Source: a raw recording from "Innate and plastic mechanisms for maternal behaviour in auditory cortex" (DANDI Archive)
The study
Mouse pups away from the nest emit ultrasonic distress calls, and virgin females can learn to retrieve them while co-housed with a mother and litter. The authors imaged calcium in excitatory or inhibitory neurons of female auditory cortex during tones, recorded pup calls and calls morphed faster or slower, asking how much sensitivity to calls is innate and how experience and oxytocin shape it.

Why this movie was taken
It is one of many recordings, not chosen for what it shows. Mouse NV37 (C57BL/6), a virgin female tested for retrieval every 12 h, was imaged at baseline, at first retrieval and 24 h later; this is the 24 h session. Two-photon imaging in vivo of a calcium indicator (type not recorded) in excitatory neurons; a cell brightens as calcium rises with firing. The session label lists calls j1a and j3a (non-prototypical) and j8a (prototypical, with the most common interval between syllables); sound times are not stored. One grey panel, 232 frames about 0.26 s apart, 59 s cut from a longer recording (raw frames 675-908 of 1220). A 3-frame running mean (0.8 s) and slight smoothing blur fast changes; contrast is fixed; motion and bleaching are uncorrected. Scale not recorded.

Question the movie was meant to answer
Which excitatory neurons, if any, change brightness while calls are played, when, and how strongly?

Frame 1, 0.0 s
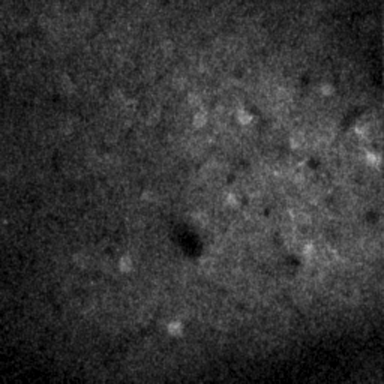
The excitatory neurons of this virgin female's auditory cortex carry a calcium indicator, so each cell body reports its own firing: spikes open voltage-gated calcium channels, calcium enters within milliseconds, and the indicator brightens, then fades over a second or so as pumps clear the calcium. Sound reaches these cells through the thalamus and through neighbouring excitatory cells, while local inhibitory neurons, unlabelled here, limit how many fire and for how long. In other work, auditory cortex responds sparsely, with few cells answering any one sound. The experiment asks which cells respond to calls with common or uncommon syllable timing, a day after this female first retrieved a pup.

At this moment the network looks mostly quiet. About ten somata stand out modestly from a diffuse glow, which is probably labelled dendrites and axons, and a few show a faint ring with a darker centre, as expected if the indicator is kept out of the nucleus. The large dark oval is probably a blood vessel, and the smaller dark spots are vessels or unlabelled cells. A single frame cannot tell whether the brighter cells are firing or simply hold more indicator or resting calcium; only a rise and decay will show that.

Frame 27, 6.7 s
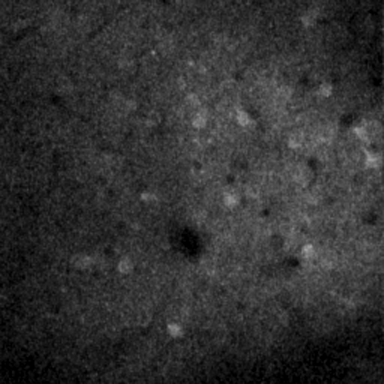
Excitatory activity moves between three widely separated sites while most of the network stays quiet. The first neuron, beyond the vessels at the edge of the labelled patch, is almost invisible at the start. By 2.0-2.3 s its soma and two opposite processes, probably dendrites, stand out sharply. The processes lose half their rise by about 3.3 s and are nearly dark by 4.6 s, while the soma fades more slowly and is still slightly raised near 6 s. That quick rise and slower decay suggests a short burst of spikes. The dendrites outshine the soma, probably because spikes spreading back into them load a small volume with calcium quickly, although local synaptic input could add to it. In other cortical neurons too, calcium signals decay more slowly in the soma than in dendrites [PMC6974354].

As this cell fades, a compact spot lights up from about 3.9 s, on the far side of the large vessel, and peaks at 4.6 s. It is clearly smaller than a soma and sits on the rim of a faint one, so it is probably a thick dendrite of that cell or of one passing by. A dim soma at the opposite edge of the field follows at 5.6 s. Both are dimmer at 6.7 s. The somata that were bright at the start hold nearly steady, so their brightness probably reflects indicator level or resting calcium. Staggered, separated events fit sparse firing, but without sound times they could be call-driven or spontaneous.

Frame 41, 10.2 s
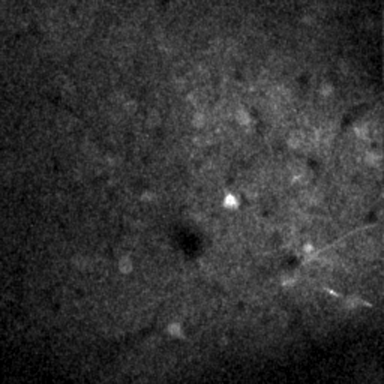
After about two seconds with only brief flashes in a few small processes, several neurons and neurites become active within about a second. The first cell from the earlier burst leads: its two opposite processes begin to brighten near 9.0 s and peak at 10.0 s. Its soma rises with them but gains less than half as much, so its dendrites again show the larger calcium rise. By 10.2 s a soma between the vessels has brightened to about three times its resting excess over the surrounding tissue, probably from a burst of spikes. It had been one of the steady cells, so its resting glow did not mark it as either active or unresponsive.

At the same time a long, thin neurite appears beside the small vessel, along with two short segments. These probably belong to cells whose bodies lie outside the plane, though a slight focus shift could help reveal them. It would not explain the soma's jump, since most neighbouring somata barely change. The near-coincidence suggests shared input, perhaps a call, but a spontaneous burst of network activity would look the same.

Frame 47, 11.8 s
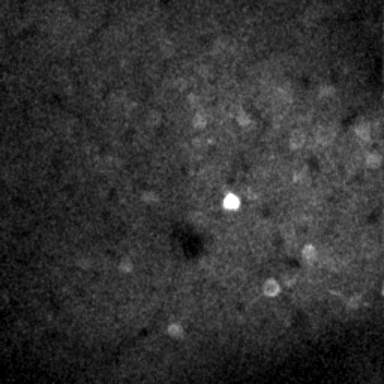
The neuron between the vessels keeps gaining calcium and then holds it, while the neurites that appeared with it fade. Its soma reaches the display limit by about 10.5-10.8 s and is still there at 11.8 s, so its true peak and any early decay are hidden. Further spiking probably sustains it, though slow calcium clearance after a strong burst could contribute. Short segments beside it, perhaps its own dendrites, show briefly around 10.8-11.0 s.

The long neurite is almost gone by 11.3 s. Just then a new soma emerges near the small vessel, becoming a clear ring with a dark centre by 11.5 s, as expected if the indicator is kept out of the nucleus. It may be firing about a second after the first cell, but a focus shift could also reveal it: the soma beside that vessel widens and several others become more ring-like. That makes the earlier near-coincidence of neurites weaker evidence for shared input. The saturated soma remains the only secure strong response here.

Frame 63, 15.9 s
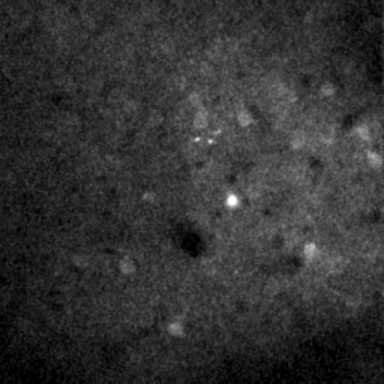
The strongly active neuron between the vessels is now clearing its calcium, but slowly. Its saturated area shrinks steadily from 11.8 s, and by 15.9 s only a small core remains near the display limit. A decline lasting over four seconds exceeds the second or so I first gave, so either spiking tapers off gradually or a heavy calcium load is slow to be pumped out. Its centre is brightest, with no dark nucleus, as it also was at rest; indicator leaking into the nucleus, which may slow decay, is another possibility, though the plane may simply graze the cell beside its nucleus.

The ring-shaped neuron near the small vessel loses half its rise by 13.3 s and is close to vanishing by 14.6 s, while the soma beside that vessel persists. This favours a calcium transient, though focus may have shifted too.

New activity is weak or confined to small processes. A soma at the border of the field brightens modestly around 13.3-13.6 s and settles within half a second, perhaps after one or a few spikes. A spot beside the lowest soma lights up near 13.8-14.1 s, then two or three clustered spots by 14.6 s, strongest near 15.1 s. The cluster is probably dendrites or axonal boutons of one cell crossing the plane. Nearby somata barely change, so no broad network response is visible.

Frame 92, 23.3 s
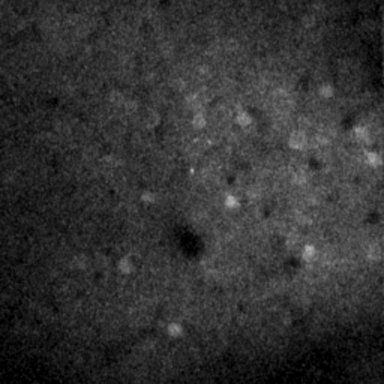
Another scatter of activity sweeps the network before it drifts back toward rest. The border neuron leads: its soma brightens sharply from 16.6 s, peaks at 17.4 s and fades over the next 2-3 s, probably after a short burst. At least six small spots and short processes, spread around the lowest soma and far beyond it, then light up almost together and peak at 17.7-18.2 s. They are probably boutons or dendrites of several cells. So many distant elements peaking within half a second suggests shared input or a small network burst, which could be call-driven or spontaneous.

The strongly active neuron between the vessels stops clearing and gains a little calcium at 16.9 s, perhaps from a few more spikes. It then dims, pausing near 19-21 s, to about the level of the other visible somata by 22-23 s. That makes its long glow a real, reversible calcium transient.

The ring-shaped neuron near the small vessel returns at 18.4-19.5 s. It rises more gradually than before, so focus drift could contribute. The lowest soma shows a short process at 19.5-20.2 s while its own brightness stays within its usual fluctuation. One isolated spot, probably a bouton or dendrite, peaks at 18.2 s, then more weakly at 20.0 and 22.8 s. Most somata stay steady, so the activity remains sparse and cannot be tied to calls.

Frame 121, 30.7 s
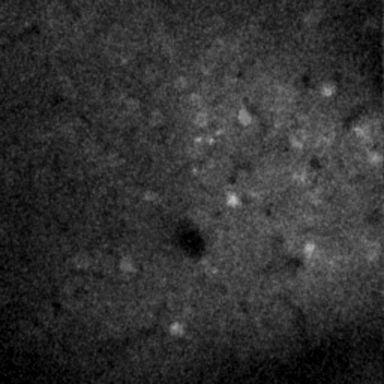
The neuron between the vessels fires again, about 14 s after its first strong response began. Its soma rises from near resting brightness at about 24.1 s to the display limit by 24.6 s, is largest near 25.1 s, then loses half its rise within about three seconds and returns to its starting level by 30.7 s. This recovery is much faster than the first, so continued spiking or a heavier calcium load probably prolonged that one, rather than slow indicator decay alone. A repeat could mean this cell prefers a recurring call, but two events without sound times cannot exclude spontaneous bursts.

The cluster of small spots rises at the same moment, from about 24.3 s, is strongest near 25.3 s and fades over a similar period. These are probably boutons or dendrites, either the active neuron's own or those of a cell sharing its input. The isolated spot follows another schedule, dark by 24.6 s and bright again at 28.2-29.4 s, suggesting a different source. Near 26.9-27.1 s the lowest soma briefly shows a process, and a separate short neurite lights up some distance from it. Most other somata stay steady, so firing remains sparse.

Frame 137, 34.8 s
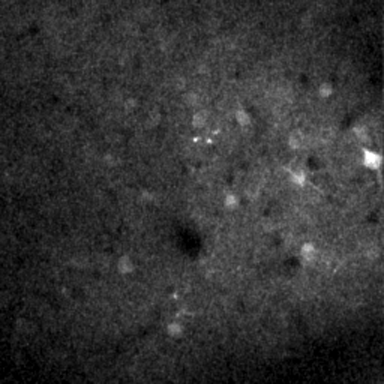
Firing passes to another set of excitatory neurons while the strongly active one between the vessels stays near rest. A soma at the edge of the labelled patch brightens by 31.5 s and loses most of its rise within about two seconds, suggesting a short burst. The border neuron that fired at 17.4 s responds again, in two steps: it brightens by 32.8 s, dims, then reaches the display limit with a process visible by 34.8 s, probably after a second, stronger burst.

Beside a second small vessel, a barely visible neuron lights up from about 33 s and is strongest near 34.6 s, along with several thin processes, probably dendrites invaded by backpropagating spikes. Neighbouring somata hold steady, so a focus shift alone is unlikely.

The spot cluster flares at 32.8-34.1 s without the neuron between the vessels, making it less likely that these boutons or dendrites belong to that cell. A separate spot lights up only around 31.5-32.0 s. The last two somatic responses fall close together, so shared input is possible, but no call can be assigned.

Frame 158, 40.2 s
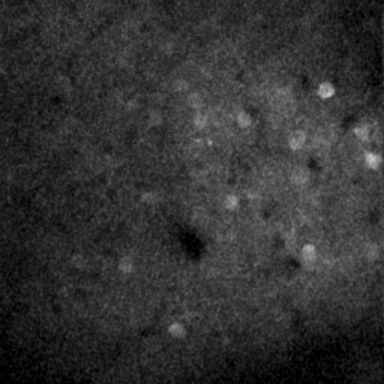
The network is mostly clearing calcium after the last burst, until one neuron fires again at the end. The border neuron stays near the display limit until about 36.6 s and is still above its neighbours at 40.2 s. Such a long tail suggests a heavy calcium load or some continued spiking.

The neuron beside the second small vessel loses its visible processes by 35.8 s, while its soma fades gradually into a faint disc by 40.2 s. Thin dendrites probably clear calcium faster because they have more membrane pumps per volume, although a small focus shift could also hide them.

The isolated spot flashes again at 36.4 s, and another spot, in the densely labelled tissue, lights up at 36.6-37.4 s and is gone by 38.4 s; both are probably boutons or dendrites of cells out of plane. The spot cluster dims without vanishing.

By 40.2 s the soma at the edge of the labelled patch that fired at 31.5 s brightens sharply, having returned almost to rest. Its neighbours do not brighten with it, so a second burst, about nine seconds after the first, is likelier than a focus change, but its trigger is unknown.

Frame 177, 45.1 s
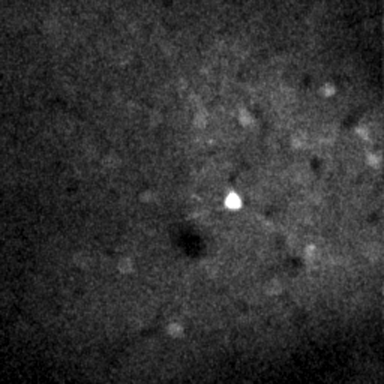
The neuron between the vessels fires strongly for a third time. Its soma is near rest at 43.5 s, clearly brighter by 44.3 s and at the display limit by 45.1 s, while its neighbours hold steady or dim. Its responses now begin roughly 14 and 20 s apart, so they follow no fixed period. That could fit a preferred call presented in shuffled order, but also irregular spontaneous bursts.

Earlier, a ring-shaped neuron near the small vessel, probably the one active before, brightens by 41.0 s, peaks near 41.7 s with a thin process and fades to a faint disc by 43.5 s. Its clear rise and decay suggest a brief burst. Around that peak, thin branches appear in the sparsely labelled tissue far from most visible somata, probably dendrites or axons of out-of-plane cells; shared input is possible.

Spots near the lowest soma light up again at 44.3 s without that soma brightening, favouring passing neurites. The neuron that fired at 40.2 s steadily clears its calcium.

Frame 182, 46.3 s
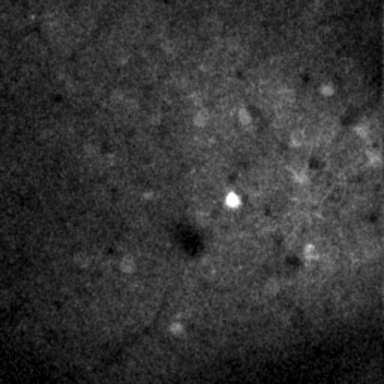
The neuron between the vessels has passed the peak of its third response and is starting to clear calcium. Its saturated area is largest at 45.1-45.3 s and roughly a quarter smaller by 46.3 s, so spiking has probably slowed, although the display limit hides the true peak. A short process pointing away from it, perhaps its dendrite, is visible until about 45.3 s and then fades.

Nearly two seconds after that soma lit up, the neuron beside the second small vessel, which fired near 34 s, begins to brighten again. It is a fuzzy patch at 45.8 s and shows short arms by 46.3 s, in the same place and with the same orientation as before, so calcium is probably filling its soma and dendrites after new spikes. Fine, crossing processes also emerge in the densely labelled tissue between it and the small vessel, probably dendrites or axons of this cell or of others. The tissue shifts slightly over the same period and some steady somata sharpen, so refocusing may reveal part of this, but it does not explain a rise centred on one known responder. Shared input with the strong neuron is therefore possible, though not yet secure.

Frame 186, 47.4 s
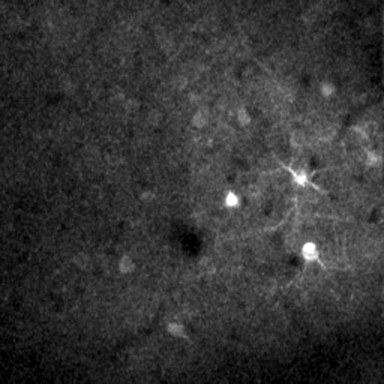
Two excitatory neurons join in strongly while the one between the vessels slowly clears calcium. The radiating neuron beside the second small vessel, already brightening at 45.8 s, sharpens from 46.6 s, and by 47.4 s its soma and several processes, probably dendrites, are bright, as expected if a burst of spikes spreads back into them. Its response is clearly larger than near 34 s.

The soma beside the small vessel follows, steady until now. It climbs clearly by 46.9 s and reaches the display limit by 47.1 s, with processes extending from it. A dimmer crescent joined to it brightens too, perhaps a second, overlapping cell. A long curved branch between the two neurons also fills with calcium, but its parent is unclear.

Neighbouring somata hold or dim slightly, so refocusing cannot explain these rises. Three strong responses starting within about three seconds make shared input more plausible, whether call-driven or spontaneous.

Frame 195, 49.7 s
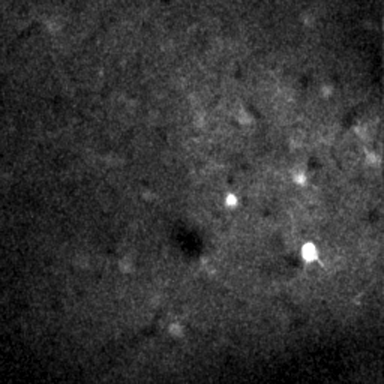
The shared burst is ending at different speeds in its three strongly active neurons. The radiating neuron clears fastest: its dendrites shorten and dim from 48.1 s and are almost gone by 49.7 s, while its soma falls below the display limit but still glows. Dendrites emptying before the soma fits their larger membrane area per volume, so firing has probably slowed or stopped. The curved branch between the cells fades by about 48.6 s.

Beside the small vessel, the dim crescent brightens until, by 48.1 s, it and the adjoining soma form one saturated oval. That could be calcium rising through a single cell or a second cell joining in; saturation hides any boundary. The oval is largest at 48.9 s and about a quarter smaller by 49.7 s, keeping one thick process, so spiking may have lasted longer here. The neuron between the vessels stops clearing steadily from about 48 s, its saturated core wavering, perhaps because of a few more spikes.

Two dim cells add weaker responses. The soma at the edge of the field that lit up at 5.6 s brightens again at 47.9 s, and in the sparsely labelled tissue the patch that glowed at 41.5 s returns at 49.2 s. They extend the episode modestly, but it still involves few cells.

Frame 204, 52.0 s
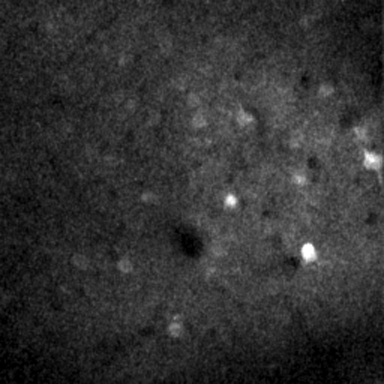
The border neuron starts a new burst while the earlier responders clear calcium at different speeds. Its soma is dim and steady until about 51.5 s, brighter by 51.7 s, and at the display limit by 52.0 s, with a thin process, probably a dendrite, now visible. It is the same cell that fired at 17.4 s and again at 32.8-35 s, so it too responds repeatedly. It joins about seven seconds after the neuron between the vessels began its third response, so it probably belongs to a separate episode.

The radiating neuron has faded to only slightly above its neighbours. The neuron between the vessels holds its calcium until about 50.4 s and then dims. The cell beside the small vessel loses its thick process by 50.7 s, yet its soma stays saturated, so continued spiking or a heavy calcium load could sustain it. A spot beside the lowest soma lights up at 50.7-51.2 s and fades, while that soma barely changes. Several short neurites also appear around the large vessel near 50.7 s. Several somata look more ring-like at that time, so slight refocusing may have revealed them, but it cannot explain the border neuron's later rise.

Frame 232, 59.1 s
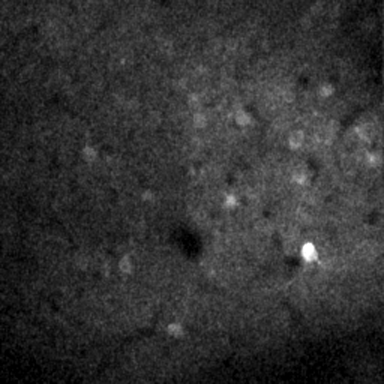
The excitatory neuron beside the small vessel fires again before it has fully cleared its last calcium load. Its saturated area shrinks steadily from about 53 s, and by 58.4-58.6 s the soma has fallen below the display limit. It then returns to that limit by 59.1 s with a short process beside it. Most neighbouring somata hold steady, so a new burst, about 12 s after the previous one began, is far likelier than refocusing. A faint thin neurite also appears nearby, but its parent is unclear.

The border neuron peaks at 52.5 s, then dims and is near its neighbours' level by 59.1 s. The neuron between the vessels approaches rest by about 55.6 s, rises slightly at 56-57.6 s, perhaps from a few spikes or a small focus change, and ends a little above rest without a fourth strong response. The spot beside the lowest soma flashes again at 54.3 s. In the sparsely labelled tissue, a soma absent at 57.9 s emerges at 59.1 s, perhaps sharing input with the refiring cell, though a focus shift could reveal it.

Overall, a few neurons respond strongly and repeatedly while most stay quiet. This fits sparse auditory coding, but without sound times no response can be assigned to a call or to experience.

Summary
Excitatory neurons in auditory cortex fire when thalamic and local input outweighs inhibition. Spikes admit calcium, the indicator brightens, and pumps restore rest. Over 59 s most visible somata change little, while a few neurons fire strongly, and nearly all of these fire more than once. The neuron between the vessels starts to rise at about 10.0, 24.3 and 44.0 s and reaches the display limit each time, clearing over roughly 5 to more than 10 s. The border neuron responds weakly near 13.6 s, then more strongly at 17.4, 32.8-35.3 and 52.5 s. The soma at the edge of the labelled patch fires at 31.5 and 40.5 s, and the ring-shaped neuron at 11.8 and 41.5 s, with a slower rise near 19.5 s.

The radiating neuron, beside a second small vessel, fires at 34.6 and 47.6 s. The cell beside the other small vessel fires from 46.6 s and refires at 59 s. Two episodes involve several elements: scattered spots peak together at 17.7-18.2 s just after the border neuron, and three neurons start within about three seconds at 44-47 s.

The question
Partly. The movie shows which visible neurons change and when, but not whether calls cause it. The strongest are the neuron between the vessels, the border neuron, the radiating neuron and the cell beside the small vessel, at the times above. All four reach the display limit, so their true strength is hidden. Weaker or briefer events occur in other somata. The pattern fits other work, in which a sound drives high firing in under 5% of auditory cortical neurons at any instant [PMC2214813]. Another recording of this mouse at the same stage, in different tissue, shows roughly three times as many active structures, so the sparseness here partly depends on the field. Without sound times, call responses cannot be separated from spontaneous firing, or j8a from j1a and j3a. One session also cannot show what is innate or changed by retrieval experience or oxytocin.

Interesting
1. The same cluster of spots flares three times, peaking at 15.1, 25.3 and 33.0-33.5 s. Only the second flare starts with the neuron between the vessels; the third comes while that cell rests. It may be axonal boutons or dendrites of an out-of-plane cell with its own schedule, sometimes sharing input. That it is not simply part of that neuron is fairly secure; its identity is not. Volumetric imaging or sparse labelling could trace the parent.

2. The neuron between the vessels loses half its calcium signal about three seconds after the peak of its second response, but only after about seven seconds in its first and third. Small new rises interrupt both slow decays, so prolonged spiking seems likelier than a fixed pump defect. Its centre is brightest even at rest, which leaves indicator in the nucleus, and slowed kinetics, possible, but would not explain why the second was faster. In trained mice, about 5% of superficial auditory neurons answer a learned chord with prolonged high-rate bursts [PMC7459331]; the likeness is suggestive only. Simultaneous cell-attached recording would distinguish these.

3. The radiating neuron fires with the neuron between the vessels at 44-47 s but without it near 34 s, and that neuron fires at 25 s without the radiating one. A small rise at the radiating cell's position at 10.5-11 s, during the other's first response, may be a weak joint event. Partners may therefore change between episodes, as if cells join different combinations for different inputs. This is tentative, with very few events. Many repeated trials of each call plus silence, with motion correction, would test it.

